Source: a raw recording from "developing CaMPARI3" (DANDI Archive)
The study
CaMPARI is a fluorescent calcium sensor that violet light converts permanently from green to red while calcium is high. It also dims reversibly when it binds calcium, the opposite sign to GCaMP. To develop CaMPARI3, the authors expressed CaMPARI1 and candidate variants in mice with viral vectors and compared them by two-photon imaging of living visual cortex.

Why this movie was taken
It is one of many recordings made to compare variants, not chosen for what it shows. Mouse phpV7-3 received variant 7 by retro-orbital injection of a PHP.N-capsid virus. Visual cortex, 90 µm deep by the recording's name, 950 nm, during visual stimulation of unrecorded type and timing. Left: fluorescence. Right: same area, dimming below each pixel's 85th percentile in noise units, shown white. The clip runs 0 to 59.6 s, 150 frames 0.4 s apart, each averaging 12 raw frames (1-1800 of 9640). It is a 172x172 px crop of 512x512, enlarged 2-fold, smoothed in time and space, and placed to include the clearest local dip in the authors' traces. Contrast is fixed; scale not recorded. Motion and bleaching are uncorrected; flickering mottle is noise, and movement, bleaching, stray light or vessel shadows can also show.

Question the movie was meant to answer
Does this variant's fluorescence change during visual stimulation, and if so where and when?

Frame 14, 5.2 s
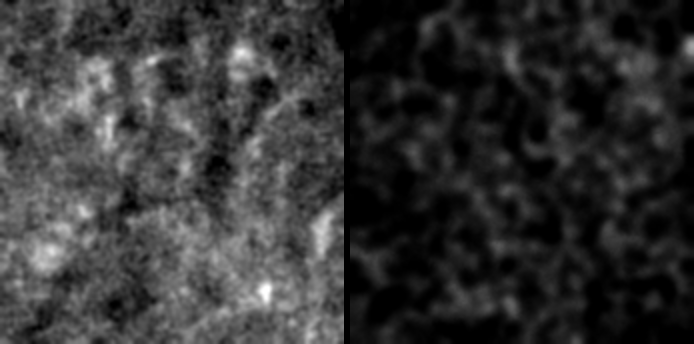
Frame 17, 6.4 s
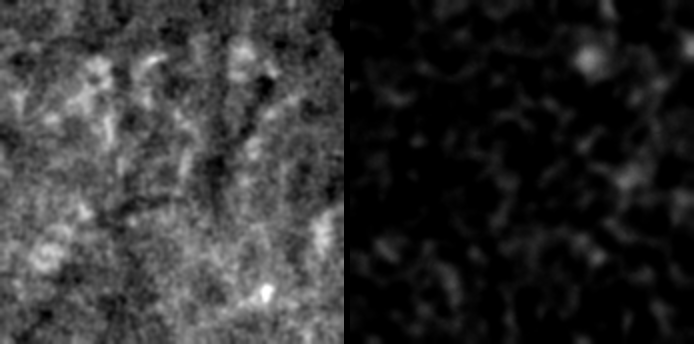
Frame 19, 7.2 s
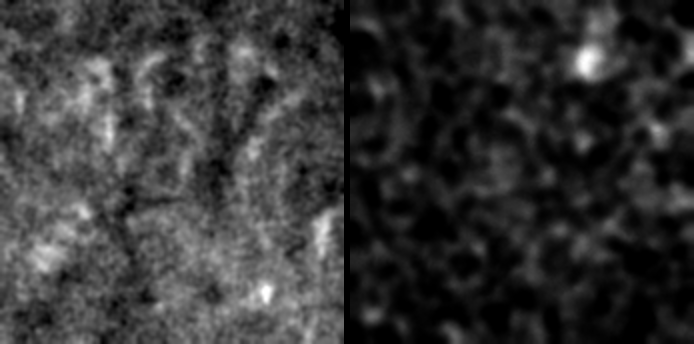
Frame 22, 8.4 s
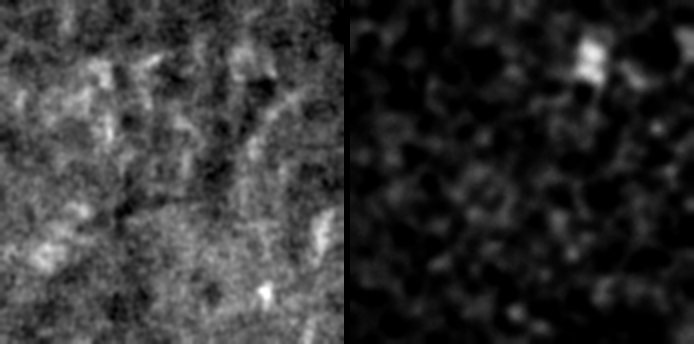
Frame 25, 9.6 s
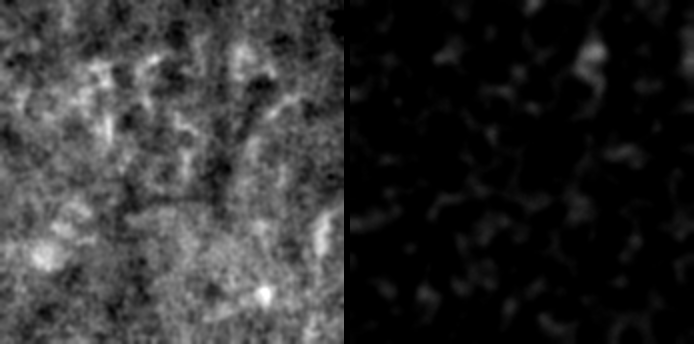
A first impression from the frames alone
One cell body dims and recovers repeatedly, well beyond the change in surrounding tissue. The cell's fluorescence fades while a compact patch fills it in the dimming map at 6.4-8.4, 32-34, 48-49 and 52 s. Shallower episodes come near 13.5, 24-25, 30 and 38 s. It is undimmed at 11.6, 44.0 and 57.6 s, so bleaching is not the cause. The notes measured about 10% at the deepest, roughly three times its share of the field-wide change. The direction is the one CaMPARI takes on binding calcium, so repeated calcium entry is the likeliest reading. A link to vision is untested, the crop was chosen for its dip, and local movement in depth or a pH change could also dim the cell.

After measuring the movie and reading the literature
A neuron's repeated dimming, perhaps to visual stimulation
One brain cell in a mouse's visual cortex really does dim and recover several times in a minute, most likely because calcium rises in it, and the dips loosely follow an 8-second rhythm seen in another mouse, so they may be responses to a visual stimulus, a behaviour already known for this kind of sensor.

First, what could not be tested: no calcium-insensitive label, no axial position and no stimulus log exist, so cause and visual link are inferred. Everything concerns one cell in one clip, chosen because it contains a dip.

The observation is real. A ring-shaped cell body, the usual look of a neuron whose sensor is mostly outside the nucleus, loses and regains brightness seven times in a minute. The deepest fall, at about 8 s, is 8.9%, while its surround changes 3.1% at most. The cell's excess over its surround varies more than twice as widely as the most variable of 870 random disks. In-plane movement is under a third of a raw pixel and unrelated, and the cell is fully bright again at 44 s, so bleaching is excluded.

CaMPARI dims on binding calcium, so repeated calcium entry is the best reading, at about 80%. Soma-confined dips also occur in three of five other recordings. Against it, the tissue is not perfectly still: in dim frames the pattern around the cell changes more than in any time-shifted control, and the neighbouring vessel shadow is 13% shallower. Slight axial movement, vessel dilation or dimming neuropil could do this. Simple defocus cannot explain the cell: even 3 px of blur removes 17% of its excess, not the 32% seen, and would take 63% from the punctum beside it, which lost 4.5%. Movement as a contributor is not excluded.

A visual link is suggestive only. A recording from another mouse and variant follows an 8.0-s cycle; its cell's template matches this cell at zero lag (r = 0.54, p 0.003 to 0.021), and excess falls in six of seven cycles, against none of seven half a cycle away. But the second half alone is not significant, one dip is out of phase, a period near 16 s fits better, and across the other recordings only 3 of 14 local traces and 2 of 5 whole frames, this movie included, reach p<0.05 uncorrected. The lab's published protocol, with 4 s of grating and 4 s of grey, would last 320 s and this recording lasts 321 s, but its use here is assumed.

The finding is ordinary. PMC9871923 reports that CaMPARI1 and CaMPARI2 neurons in mouse visual cortex dim during gratings, at the same wavelength and frame rate, with example traces described in its Figure 4A caption. PMC6202339 describes similar CaMPARI2 recordings. Only the variant and systemic delivery are new. No CaMPARI3 paper was found. The full recording with its stimulus log would settle the visual question.

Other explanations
1. Axial or local tissue movement as the main cause (about 13%). For: similarity of the surroundings falls below all nulls and the adjacent vessel shadow is 13% shallower in dim frames. My first draft said the vessel was unchanged; the measurement contradicts that. Against: simple blur would hit the punctum far more than the cell, and spot, streak, patch and blob stay within their nulls. Blur is only a stand-in for axial movement, so a small contribution is not excluded. Vessel dilation or dimming neuropil could also cause the pattern change; not separated.
2. Field-wide gain, blood absorption or stray light as the whole cause (about 2%). For: frame and cell dim together. Against: the threefold slope and the steady control structures. The field-wide part itself remains unexplained.
3. pH change in the cell (about 4%). Not testable here.
4. Bleaching (under 1%): the cell is fully bright at 44 s.
5. Spontaneous rather than visual calcium rises (about 40% within the calcium reading). For and against as listed under the best explanation.

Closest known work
Nearest: PMC9871923 (opened). Same: CaMPARI1 and CaMPARI2 in mouse V1, 950 nm, 30 Hz, 512x512, 4 s drifting gratings with 4 or 8 s of grey, and 'fluorescence decreases during the presentation of a visual stimulus in some of the recorded neurons'. The Figure 4A caption says example traces of such cells are shown; I did not see the figure. Differs: parent sensors and local AAV injection.
PMC6202339 (opened): CaMPARI2 in mouse V1, 950 nm, 4 s grating with 8 s blank; the Fig. 4b caption describes example cell traces. Differs in sensor.
PMC10570384 (opened): 4 s plus 4 s gratings, but with jGCaMP7s; CaMPARI2 used for photoconversion.
Fosque et al. 2015 is cited by PMC9871923 for the same dimming; not found in the search and not opened.
Left as new: only one cell with variant 7, given systemically.

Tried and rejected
Motion correction with the cell masked out: no effect (a check failed on a function argument). Shared gain: rejected. A 12-s cycle: R2 0.04 in this cell. Defocus imitated by blur: does not reproduce the cell's fall, but the surroundings do change more than chance. 8-s test elsewhere: rec_15979891 cells r = 0.32 (p 0.049), 0.36 (0.058), 0.04 (0.45), other structures 0.24 (0.050) and -0.31 (0.97); rec_15979256 0.14 (0.16) and 0.21 (0.22); rec_15979923 four traces, p 0.09-0.58; rec_15979905 0.47 (0.002) in a bright structure that is no evident soma, -0.01 in another, frame -0.07 (0.63). None corrected for number of traces. Orientation tuning is not testable in under eight cycles.

